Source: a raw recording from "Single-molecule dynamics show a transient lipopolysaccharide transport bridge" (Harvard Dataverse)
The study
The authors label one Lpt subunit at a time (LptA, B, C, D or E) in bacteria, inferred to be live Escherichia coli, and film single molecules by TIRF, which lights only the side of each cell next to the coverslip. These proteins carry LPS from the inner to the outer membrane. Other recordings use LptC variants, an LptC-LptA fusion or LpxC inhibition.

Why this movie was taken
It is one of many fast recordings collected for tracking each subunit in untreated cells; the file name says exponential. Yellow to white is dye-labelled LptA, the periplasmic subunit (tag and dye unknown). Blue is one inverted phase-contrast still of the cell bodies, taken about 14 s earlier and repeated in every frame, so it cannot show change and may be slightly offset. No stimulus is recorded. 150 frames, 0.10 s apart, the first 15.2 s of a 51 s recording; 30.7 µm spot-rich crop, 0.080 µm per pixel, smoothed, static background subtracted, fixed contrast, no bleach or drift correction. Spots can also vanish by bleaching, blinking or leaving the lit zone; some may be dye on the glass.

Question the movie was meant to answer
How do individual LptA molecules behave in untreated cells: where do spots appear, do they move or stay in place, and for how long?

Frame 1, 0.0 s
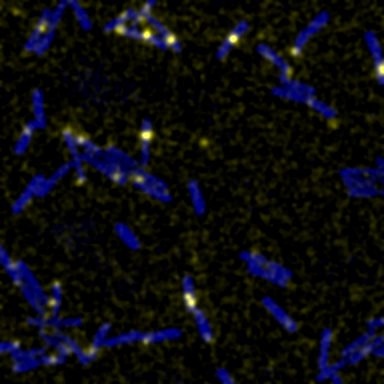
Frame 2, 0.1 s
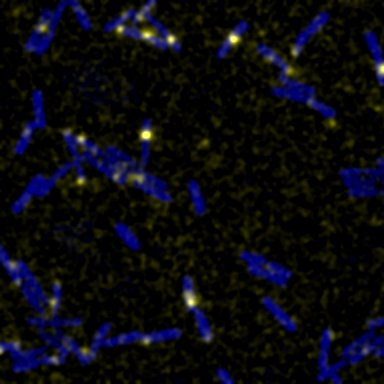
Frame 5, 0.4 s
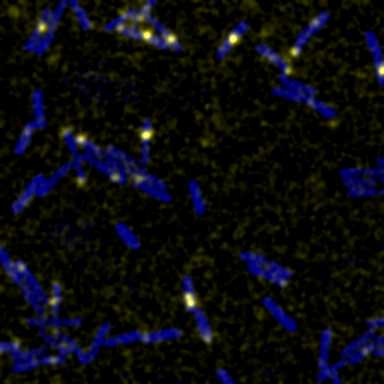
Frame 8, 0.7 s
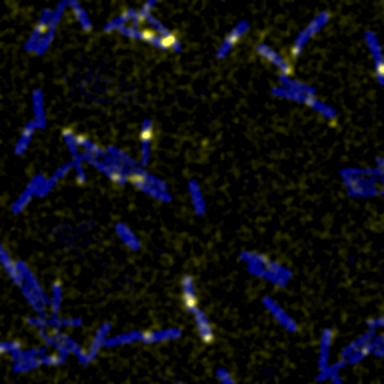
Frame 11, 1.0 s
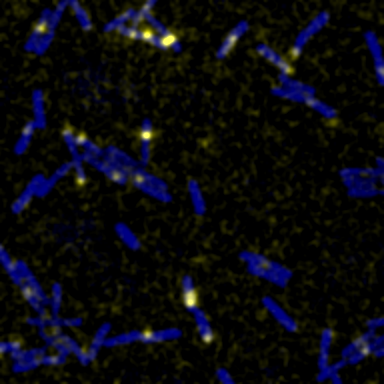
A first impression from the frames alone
Held LptA is as still as an outer-membrane-anchored protein, which points to attachment through LptD and not LptC alone. Frames: compact LptA at these sites keeps its position for the whole 15.2 s. The summary puts typical held copies within about 0.07 µm over 0.4 s, no more than localisation error. From companion recordings (summary, not these frames), LptE is equally still and LptC wanders more. Established: LptA can bind both LptC and LptD, and outer-membrane proteins diffuse very little. Inference: the still LptA is probably anchored on the LptD side, in a full bridge or in an LptA-LptD half-bridge. Dye on glass under a cell would look equally still, and LptC's crowded field inflates its apparent motion.

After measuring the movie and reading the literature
Held LptA is as still as outer-membrane LptE
In two movies 59 of 86 long-lived LptA spots on cells stayed put about as firmly as the outer-membrane subunit LptE (7 of 8, one movie), against 29 of 231 for the inner-membrane subunit LptC, but some LptC and LptB also stay put, so stillness alone cannot say which partner holds LptA.

Nothing in these files perturbs LptD or LptC, so what holds LptA is inference. The tests that would decide it (LptA mutants, LptD depletion, untagged dyed cells, two colours) could not be run.

LptA is the soluble link of the LPS bridge: it can bind LptC at the inner membrane and LptD at the outer. The first reader argued that LptA as still as an outer-membrane protein must be held by LptD.

The stillness is real. At 3 of 4 named sites LptA is fitted in every frame and moves 35-54 nm over 0.4 s and 32-63 nm over 10 s, like a bright spot on glass (49-51 nm). The triangle site is not clean (110 nm at 10 s). The two brightest sites are clipped and never bleach in steps, so they may hold several dyes.

Across movies, 40/57 and 19/29 long on-cell LptA tracks are still, against 7/8 for LptE, 15/159 and 14/72 for LptC and 7/22 for LptB. The exact share is soft: for LptA it rises from about 0.54 to 0.9 as dim spots are excluded, although LptA exceeds LptC at every threshold. Blur during each exposure and the choice of a spot-rich crop may inflate it. Crowding does not explain LptC's motion: isolated, brightness-matched LptC still moves 185 and 137 nm against 77 and 67 for LptA, and 20/20 static spots planted in LptC cells come back at 69-106 nm. Glass dye is minor for LptA (20- and 49-fold on-cell excess) but less so for LptE (about 6-fold). Dye preferring cells is not excluded.

The sharper inference does not follow. Tracks chosen only for being still in their first 1.5 s remain still later in 39/44 for LptA and 4/4 for LptE, but also in 7/7 for LptB and 12/19 for LptC. A complete bridge predicts this, since every member is then tied to the outer membrane. TonB shows that an inner-membrane protein can also be confined (PMC5147803). So stillness argues against LptA riding on a freely moving LptC, but not for the LptD side alone.

Duration hints at more: after 1 s, LptA holds end at 0.21 per s and LptC holds at 0.84 and 0.69, while planted static spots end at 0.04-0.09. Beyond 3 s the intervals overlap, so half-bridges are allowed, not shown.

The record's title announces a transient bridge, with Figure 1 data per subunit. The paper itself could not be opened; that it already reads stationary molecules as bridges rests on title and memory. The nearest paper opened, PMC11898776, cites it for bridge formation. Only the half-bridge idea may be new, and it is untested.

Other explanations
1. Full bridge only (about 40%): explains still LptC and LptB too (12/19 and 7/7). Against: after 1 s LptA holds end at 0.21 per s in both movies, LptC at 0.84 and 0.69. But for holds of at least 3 s the intervals overlap: LptA 0.15 [0.09-0.25] and 0.18 [0.10-0.38], LptC 0.39 [0.21-0.85] and 0.27 [0.12-0.66], LptB 0.15 [0.06-0.35].
2. Half-bridge on LptD contributes appreciably (about 25%): larger still share and longer early holds for LptA; not separable from labelling, copy number or slow LptC drifters.
3. Dye or aggregates stuck to cells or glass (about 15%): held LptA is 20 and about 49 times denser on cells than off, but LptE only about 6 times, and dye that prefers cells is not excluded. The upright and triangle sites clip (42% and 34% of aperture pixels) and show no bleaching step in 15 s, so single-molecule status is unproven there.
4. LptA caught in peptidoglycan, in oligomers or in an inner-membrane complex immobilised another way (about 20%): untested.
5. Crowding as the main cause of LptC motion: rejected.
6. Drift: at most 0.7 pixel by an image shift that includes changing spots; steady sites limit it to tens of nm.
Full and half-bridges (1, 2) are the two forms of the best explanation and together carry its 65%.

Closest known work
Nearest opened: PMC11898776 (passages read). It cites the source paper for single-molecule detection of Lpt bridge formation in E. coli, and proposes that outer-membrane docking points are not limiting and that joining to the inner-membrane part is the control step. Same: bridge logic. Differs: no LptA molecule tracking in the passages read.
PMC10842706 (source, tried, not openable): same data and, by title and recalled abstract, the same logic that stationary Lpt proteins are in bridges.
PMC8727689 (passages read): LptA joins LptC and LptD and is degraded when either side is missing; biochemistry, no tracking.
PMC5147803 (passages read): FepA and TonB are each confined in their membranes (0.18 and 0.27 um radius), so an inner-membrane protein can be confined too; different proteins.
PMC10794137 and PMC13742822: opened, no matching passages.
Left as possibly new: only the untested idea that still LptA includes long-lived LptA-LptD half-bridges.

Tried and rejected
Crowding as the cause of LptC motion. Glass dye as the bulk explanation for LptA, not for cell-preferring dye. Saturated sites as the source of the still share (still 34/51 and 16/26 without them). Selection making the stillness: reduced by choosing on the first 1.5 s only. Residual 3 s diffusion to separate LptA from still LptC: raw p=0.047, but planted static spots in the LptC movies are raised too (medians 1.5 and 2.6 against 0.5 x10^-4 um2/s), so not trusted. Hold lifetime as proof of half-bridges: intervals overlap beyond 3 s. Corrected from the first draft: planted spots span 69-106 nm, not 50-82, and the on/off-cell excess is only about 6-fold for LptE.
Processing: one plane, so no projection. Smoothing, 2x enlargement and 100 ms exposure blur fast copies, and the spot-rich crop and threshold favour bright, still ones; these can inflate the still share and clipping blunts brightness. They cannot readily make LptC move more than planted static spots.

